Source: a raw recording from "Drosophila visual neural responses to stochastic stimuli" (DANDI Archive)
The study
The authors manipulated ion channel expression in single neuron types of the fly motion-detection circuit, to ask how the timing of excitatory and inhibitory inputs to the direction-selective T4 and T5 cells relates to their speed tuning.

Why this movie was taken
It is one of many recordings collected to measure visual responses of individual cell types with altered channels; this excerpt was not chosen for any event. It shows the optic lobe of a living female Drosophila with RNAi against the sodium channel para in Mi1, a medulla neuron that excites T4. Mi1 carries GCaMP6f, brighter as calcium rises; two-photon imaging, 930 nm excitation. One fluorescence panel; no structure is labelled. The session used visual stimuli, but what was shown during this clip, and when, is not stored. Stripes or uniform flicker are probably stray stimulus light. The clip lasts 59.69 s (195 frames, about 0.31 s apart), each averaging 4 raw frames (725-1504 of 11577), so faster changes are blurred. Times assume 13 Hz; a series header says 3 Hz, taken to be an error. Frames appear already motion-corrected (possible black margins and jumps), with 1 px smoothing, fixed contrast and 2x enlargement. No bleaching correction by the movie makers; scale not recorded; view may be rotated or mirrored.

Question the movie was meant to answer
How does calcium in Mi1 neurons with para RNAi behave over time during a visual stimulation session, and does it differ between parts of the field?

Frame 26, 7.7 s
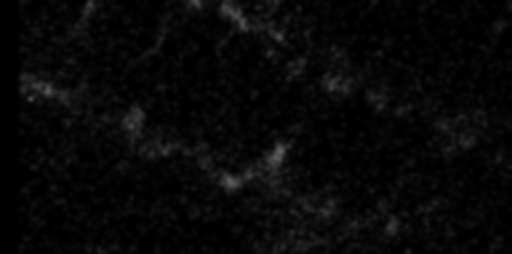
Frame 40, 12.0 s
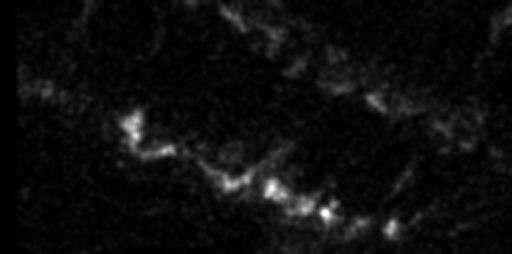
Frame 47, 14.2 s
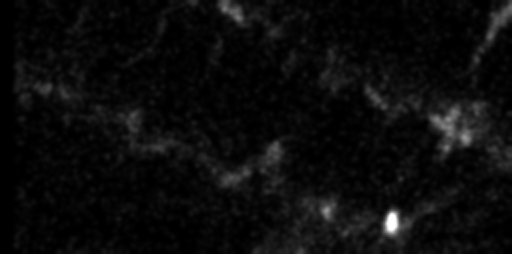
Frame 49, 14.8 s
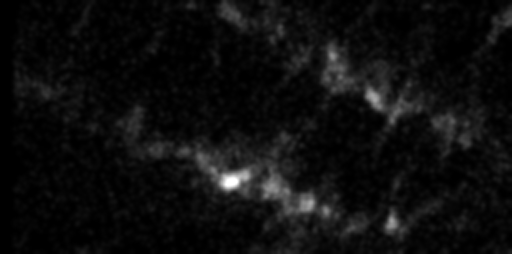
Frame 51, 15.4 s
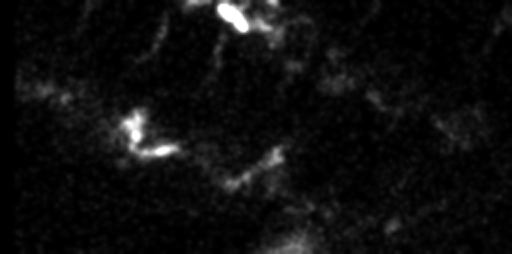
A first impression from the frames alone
Ordered calcium sweeps in both directions and a row-wide rise recur after about 39 s. The near-to-far sweep at 3.7-4.6 s returns at 42.8-43.7 s. The row-wide rise at 12.0 s returns at 51.4 s, and the far-to-near sweep at 14.2-15.4 s returns at 53.2-54.5 s. Order and pace match within about a frame. A looped motion sequence is the simplest inference. If so, this unannotated clip contains its own repeat trials, so trial-to-trial reliability of para-RNAi Mi1 could be measured without the stimulus record. The events at 21-37 s have no second pass in the clip.

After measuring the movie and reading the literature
Fly visual neurons repeat two moving-stimulus sweeps
Two ordered sweeps of calcium across one fly's visual neurons came back 39.1 seconds later with the same order and pace, most simply because the same moving pattern was shown twice, but a slower rise returned only loosely and the pattern seems to change before the clip ends.

What cannot be tested comes first. The stimulus log, the rest of the recording and an unmanipulated Mi1 fly were not available, so the stimulus is inferred and nothing here bears on para.

Mi1 cells form columns in the medulla, one per point in visual space, so an edge crossing the eye should light them in order. At frames 13-16 calcium rises from the left to the right end of both rows in about 0.9 s; at 47-51 it runs back. The two orders are opposite, r=-0.95.

Both sweeps recur 127 frames later. Peak frames agree within one in 15 of 15 regions for each of the 2 sweeps, and 66 of 72 blocks chosen without hand-drawn regions have their best lag at 126-128 frames. The lag is 127.08 frames, 39.10 s at the nominal 13 Hz. Median amplitude ratios are 1.02 and 1.03. Three of 17 hand-drawn regions prefer other lags, and the 15-region timing set leaves out two of these. Duplication, motion and stray light do not explain the repeat; averaging four raw frames blurs timing but cannot create ordered sweeps.

The third event does not fit as well. The row-wide rise returns near 168-171, but starts 3-4 frames late and is strongest elsewhere; region by region the match runs from -0.11 to 0.91. Outside the sweeps and the rise there is no repeat at 127 frames (r=0.18). 'Within about a frame' therefore holds for 2 of 3 events.

The sequence may also end. At frame 179, about 110 s into the session, background doubles, the largest step in the clip, and an event appears that the first pass does not predict. I infer a change of stimulus or screen; a brighter screen with the loop continuing is not excluded. None of five clips from other flies, all later in their sessions, has a joint 127-frame peak. Folding all 11577 frames at 39 s is thus untested and doubtful.

The best explanation is ordinary: a timed motion sequence was shown more than once. The nearest paper opened, PMC13211874, imaged Mi1 with GCaMP6f and began its T4/T5 recordings with edges in four directions, averaging over repetitions. Two further fast events here, on another image axis and opposed to each other, would suit such a set, but neither has a second pass. The source paper could not be opened. What is left is practical: two internal repeats and a probable stimulus boundary.

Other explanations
1. Epochs in random order that happened to recur at one spacing: about 0.15. Still stimulus-driven. Two matched sweeps 34 frames apart argue against it; the loose rise leaves it open.
2. Spontaneous travelling activity: about 0.02. Sub-frame repeat of two opposite sweeps argues against it.
3. Artefact of motion, duplication, averaging or stray light: about 0.01. Averaging 4 raw frames blurs but cannot create ordered sweeps or a repeat.
4. The slow rises (37-44, 70-78, 113-118, 167-171) are a more variable process on top of the sweeps (another stimulus part, adaptation, state or retinal movement): about 0.4. Not testable without the log.
5. The loop runs through all 11577 frames, as the proposed folding assumes: about 0.15. Against: the step at 179 and no 127-frame peak in 5 of 5 later clips from other flies. Not tested in this recording.

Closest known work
Nearest: PMC13211874 (opened). Same: two-photon GCaMP6f in Mi1 with ON responses to light; ON and OFF edges moving in four directions shown at the start of T4/T5 recordings for ROI selection, with responses averaged over repetitions. Different: C2 silencing rather than para RNAi; the edge block is described for T4/T5, not Mi1; passages read show no sweep across a Mi1 population and no 39 s loop.
PMC6823504 (opened): Mi1 voltage imaging at about 13 Hz under a roughly 10 min full-field stochastic binary stimulus. Same: cell type, frame rate and stochastic stimulus. Different: full-field, no sweeps.
PMC5047565 (opened): T4/T5 responses by direction; different cells.
PMC8371135 (opened) and PMC7485980 (opened): background only, no Mi1 motion sweeps in passages read.
PMC5435463 (not opened; abstract): T4 input wiring.
Left as new: only a description of this clip (lag, repeat precision, background step); no new biology.

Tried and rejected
Duplicate frames, saturation, motion and stray light as the cause of the repeat: rejected. A 127-frame repeat in five other clips: not found. Repeat outside the events: not found (r=0.18). The 21-37 s events one period later: cannot be run, as frame 68 plus 127 is the last frame. Folding all 11577 frames: cannot be run. A fixed delay between the rows within a column: signs were mixed, so no claim. B4r, dim during sweeps and peaking just after (r=-0.36 with B4 at lag 0), might be an opposite-polarity cell; one structure, not pursued.

